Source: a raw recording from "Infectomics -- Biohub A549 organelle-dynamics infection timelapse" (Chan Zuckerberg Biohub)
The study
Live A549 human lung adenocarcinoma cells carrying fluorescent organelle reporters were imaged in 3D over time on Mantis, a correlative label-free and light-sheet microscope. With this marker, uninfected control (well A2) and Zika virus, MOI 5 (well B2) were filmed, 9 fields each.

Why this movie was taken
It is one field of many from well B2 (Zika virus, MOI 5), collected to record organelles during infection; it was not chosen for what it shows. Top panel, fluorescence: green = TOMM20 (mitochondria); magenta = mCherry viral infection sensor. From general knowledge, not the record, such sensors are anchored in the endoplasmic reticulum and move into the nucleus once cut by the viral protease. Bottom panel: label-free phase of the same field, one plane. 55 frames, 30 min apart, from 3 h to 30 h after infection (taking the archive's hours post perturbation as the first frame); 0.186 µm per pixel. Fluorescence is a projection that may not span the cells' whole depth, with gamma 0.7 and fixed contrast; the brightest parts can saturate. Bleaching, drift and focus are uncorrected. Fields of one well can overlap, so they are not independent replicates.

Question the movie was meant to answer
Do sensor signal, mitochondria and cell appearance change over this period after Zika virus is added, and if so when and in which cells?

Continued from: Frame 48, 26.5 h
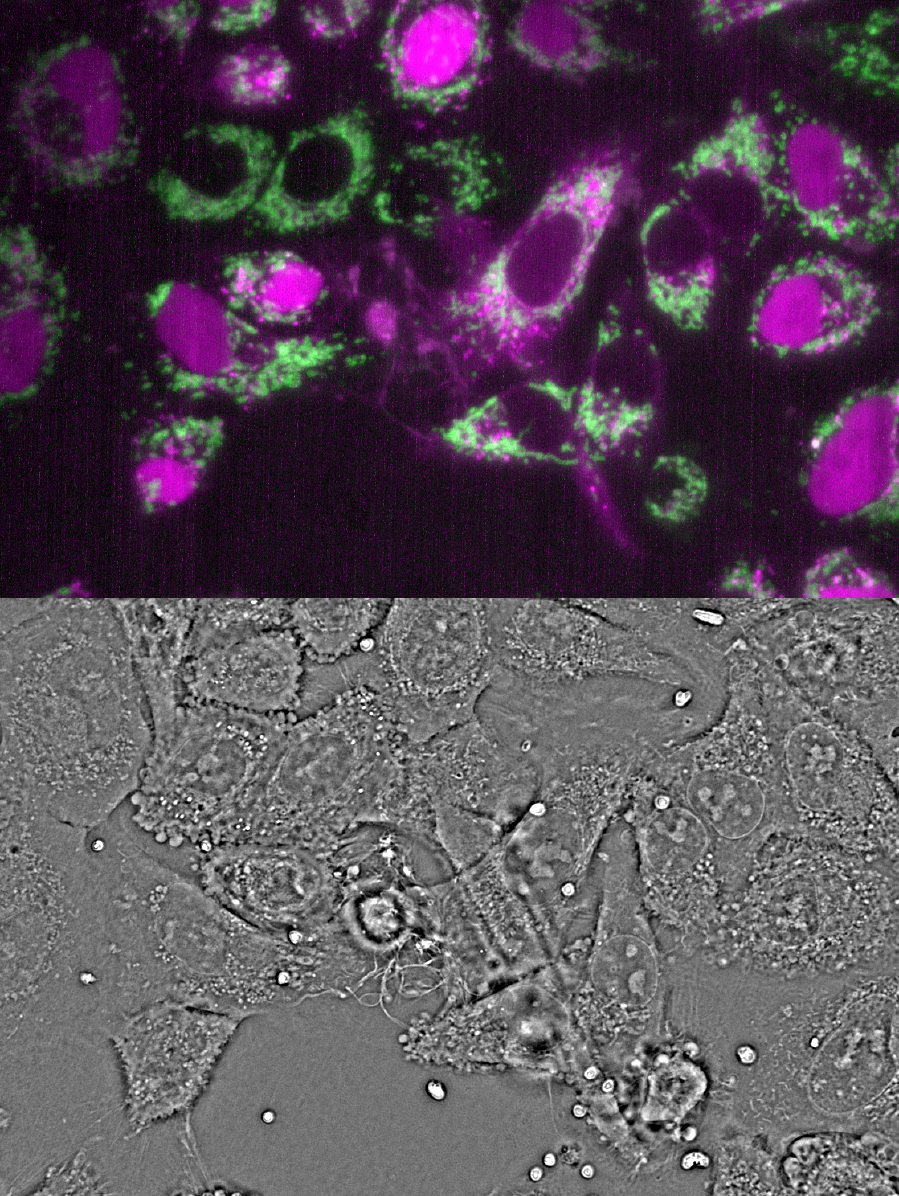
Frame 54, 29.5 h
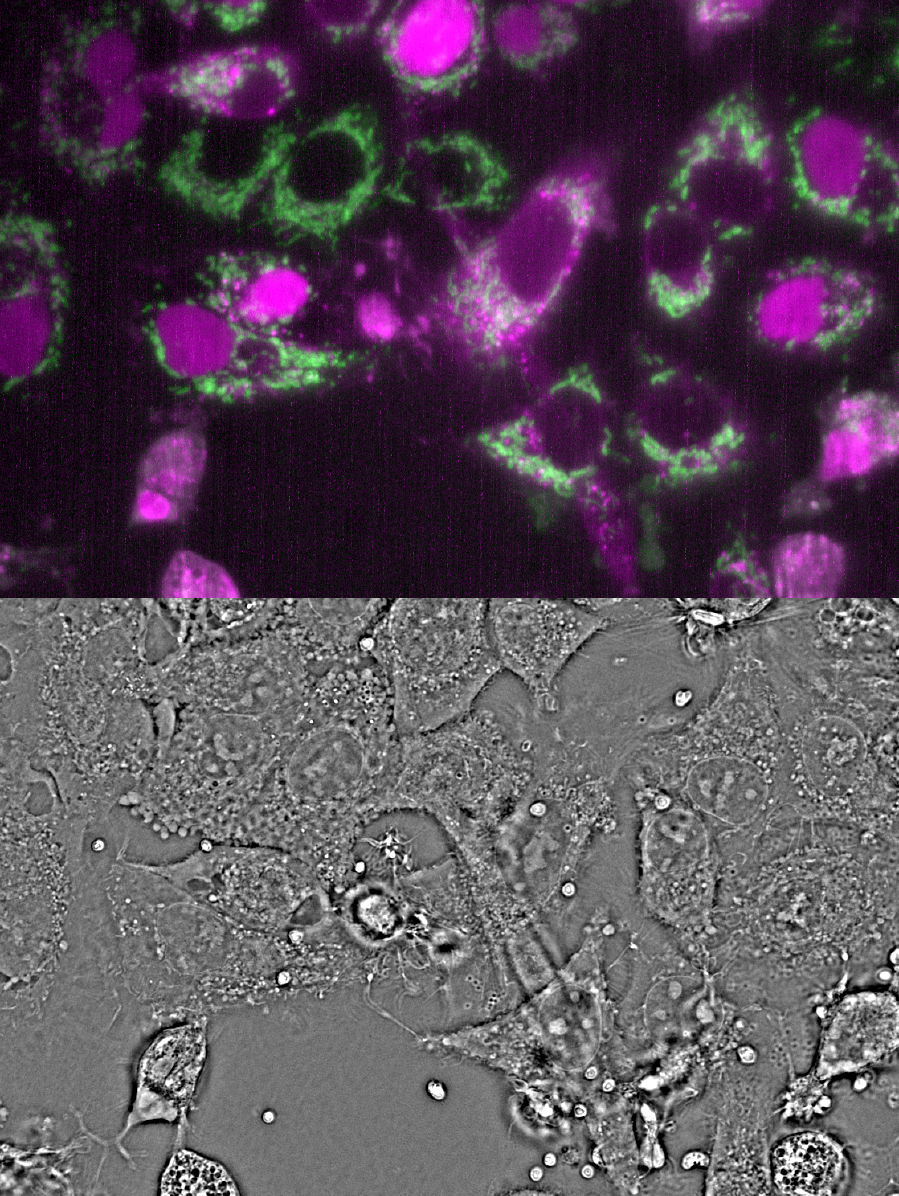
Injury becomes widespread among cells with long-standing bright nuclei. The lower-left cell collapses into blebs by 27 h, and by 28.5 h it is a smooth body with diffuse sensor, one dense sensor-rich ball, probably condensed nucleus, and no distinct TOMM20. A bottom-edge cell below it is already a void-filled body by 27.5 h. Another at the lower right blebs by 27 h and rounds into a similar void-filled body by 28.5 h. The large right-hand cell contracts and blebs at 28 h as its nucleus shrinks, its nuclear sensor having risen for about 15 h. Apoptotic blebbing followed by loss of internal compartments is likely; void-filled bodies also recall Zika-induced vacuolation.

Strong nuclear sensor before collapse fits viral protease activity, but the top-edge cell and the surviving pair member also have bright nuclei and remain attached, so release alone does not set the time of death.

The sensor-poor blebbing cell breaks into faint TOMM20 remnants by 27.5 h, settling death over mitosis. One daughter of the upper-left division respreads with a clear, sensor-low nucleus while its sister settles above it, so that cell finished mitosis. The old sphere's sensor stays bright. Several sensor-poor cells keep filamentous mitochondria.

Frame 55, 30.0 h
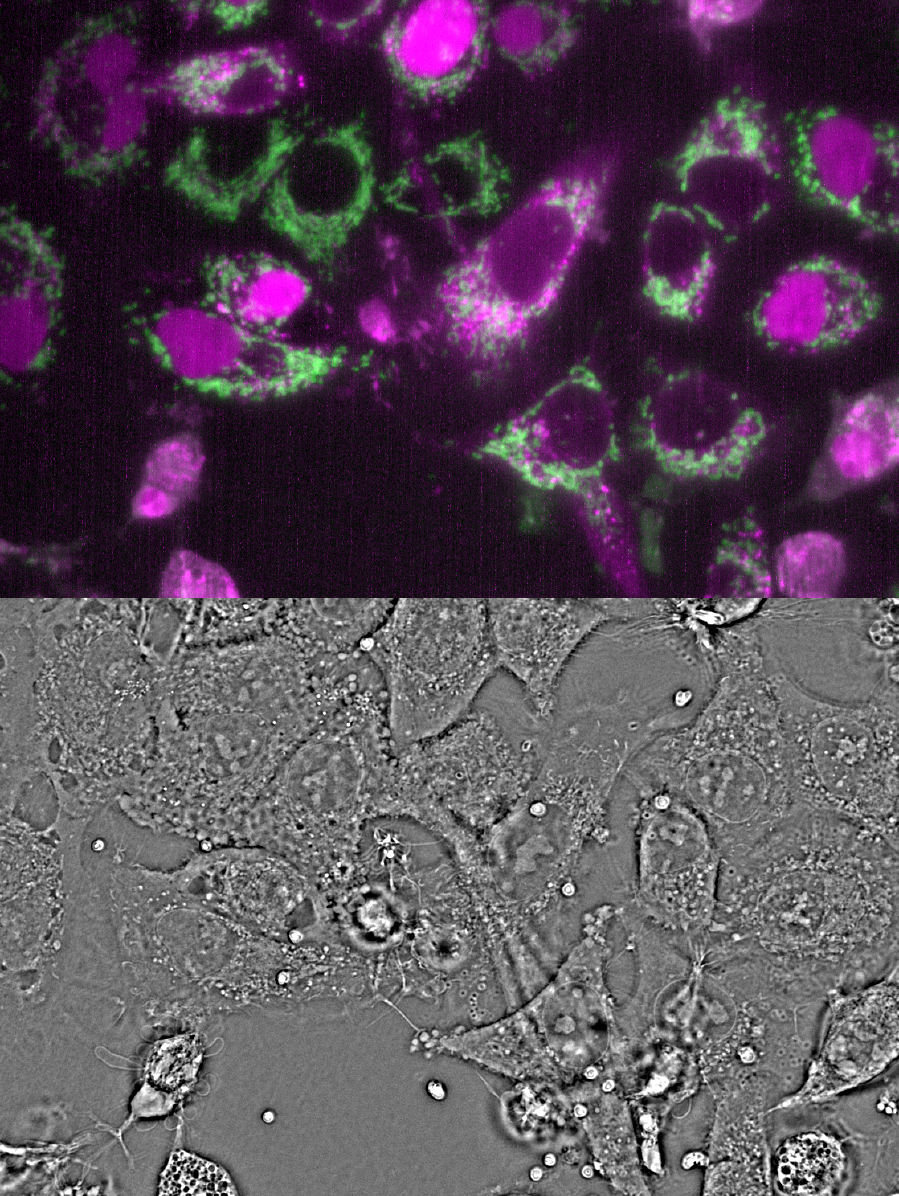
The right-hand cell that blebbed at 28 h is not clearly dead. By 30 h its blebs have given way to a smoother body with a tapered, attached tail, into which diffuse sensor extends. Its cortex has probably relaxed and partly re-adhered, but it shows no distinct mitochondrial network, so recovery is unproven. The cell at the lower-left gap goes the other way, shrinking further, with thin membrane loops around it that could be late blebs or retracting edges.

Elsewhere little changes in half an hour. The top-edge cell, the surviving pair member and several others keep bright nuclei while their mitochondria remain distinct, so release can precede collapse by many hours. The large elongated cell in the middle of the sheet, descended from the top cell that divided at 8.5 h, still holds most of its sensor around its mitochondria. Two sensor-poor cells keep their networks, now with more loops around sensor puncta.

The movie thus ends with nuclear accumulation and injury varying from cell to cell. In two uninfected control fields nuclei stay dimmer than the cytoplasm to 30 h, so the accumulation goes with virus treatment; the cause of each death stays open.

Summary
These A549 cells crawl, remodel mitochondria and divide throughout, while nuclear sensor signal and cell injury spread unevenly among them. Zika polyprotein is processed at the ER by host proteases and NS2B-NS3, so an ER-tethered sensor would send mCherry to the nucleus as viral protease accumulates. From 3 to about 8 h, nuclei stay at baseline and mitochondria are mostly filamentous. Rounding from 7.5 h proves mitotic, and divisions continue to about 26 h, with networks re-forming in daughters.

Nuclear sensor rises from about 8.5 to 9 h in the top-edge and gap-border cells, doubles there by 10.5 to 11 h, and follows in the joined pair, the lower-left cell and others between 10 and 20 h. The gap-border cell collapses into blebs at 15 h, about 6 h after its rise began. A left-edge cell follows by 20 h, one member of the pair by 24.5 h, and several more from 22 to 28 h, including sensor-poor ones. The pair, joined but always two cells, shows voids from 18.5 h. At 30 h, attached cells with bright nuclei and distinct mitochondria remain beside collapsed bodies.

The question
Yes for the sensor. The share of detected nuclei brighter than their surrounding cytoplasm goes from none at 3.5 h to about a fifth at 13 h and about two fifths from 16 h. Another field of the same well, which may overlap, behaves alike. In two uninfected fields it never exceeds 3%, and divisions there do not raise it, so nuclear accumulation goes with virus treatment; NS2B-NS3 cleavage is the likely cause. A comparable ER-anchored reporter moved from about 8 h in dengue infection [PMC9640912]. Not every cell responds: the tapered cell and the large elongated mid-sheet cell keep most sensor cytoplasmic, and sensor-poor cells cannot report. Mitochondria show no shared early change; lasting granularity or loss appears mainly in injured or sensor-releasing cells after 18.5 h. Phase shows persistent voids, contraction and blebbing, beginning at 15 h and commonest after 22 h; comparable collapse was not seen in sampled control frames. Two control fields from one well, without viral staining, do not prove the cause of any one death.

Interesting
1. Nuclear sensor does not set the time of death. The gap-border cell dies about 6 h after its nucleus starts to brighten, the right pair member after some 12 h, and the top-edge cell is still attached after 21 h. Host tolerance or viral load may differ; confidence is moderate to high for the spread, low for the reason. Track single cells in infected and control wells with a death dye, then stain viral NS3.

2. Several collapsed cells become rounded, void-filled bodies with diffuse sensor and little distinct TOMM20 (20.5, 24, 27.5 and 28.5 h). In other Zika-infected cells, ER-derived vacuoles accompany paraptosis-like death, and apoptosis is also reported [PMC6971992]; blebbing before this state fits the latter too. The appearance is clear, the mechanism uncertain. Combine an ER lumen marker, a caspase reporter and caspase inhibition.

3. The large spaces beside the joined pair at 22 h look as smooth as the cell-free gap, those beside its left member hold no more sensor than the gap, and they are much reduced by 30 h. They may be openings from retracting cell edges, which would weaken the vacuole reading, although a swollen ER lumen would also exclude sensor. Confidence is low to moderate; a membrane dye and extracellular dextran in 3D would separate the two.

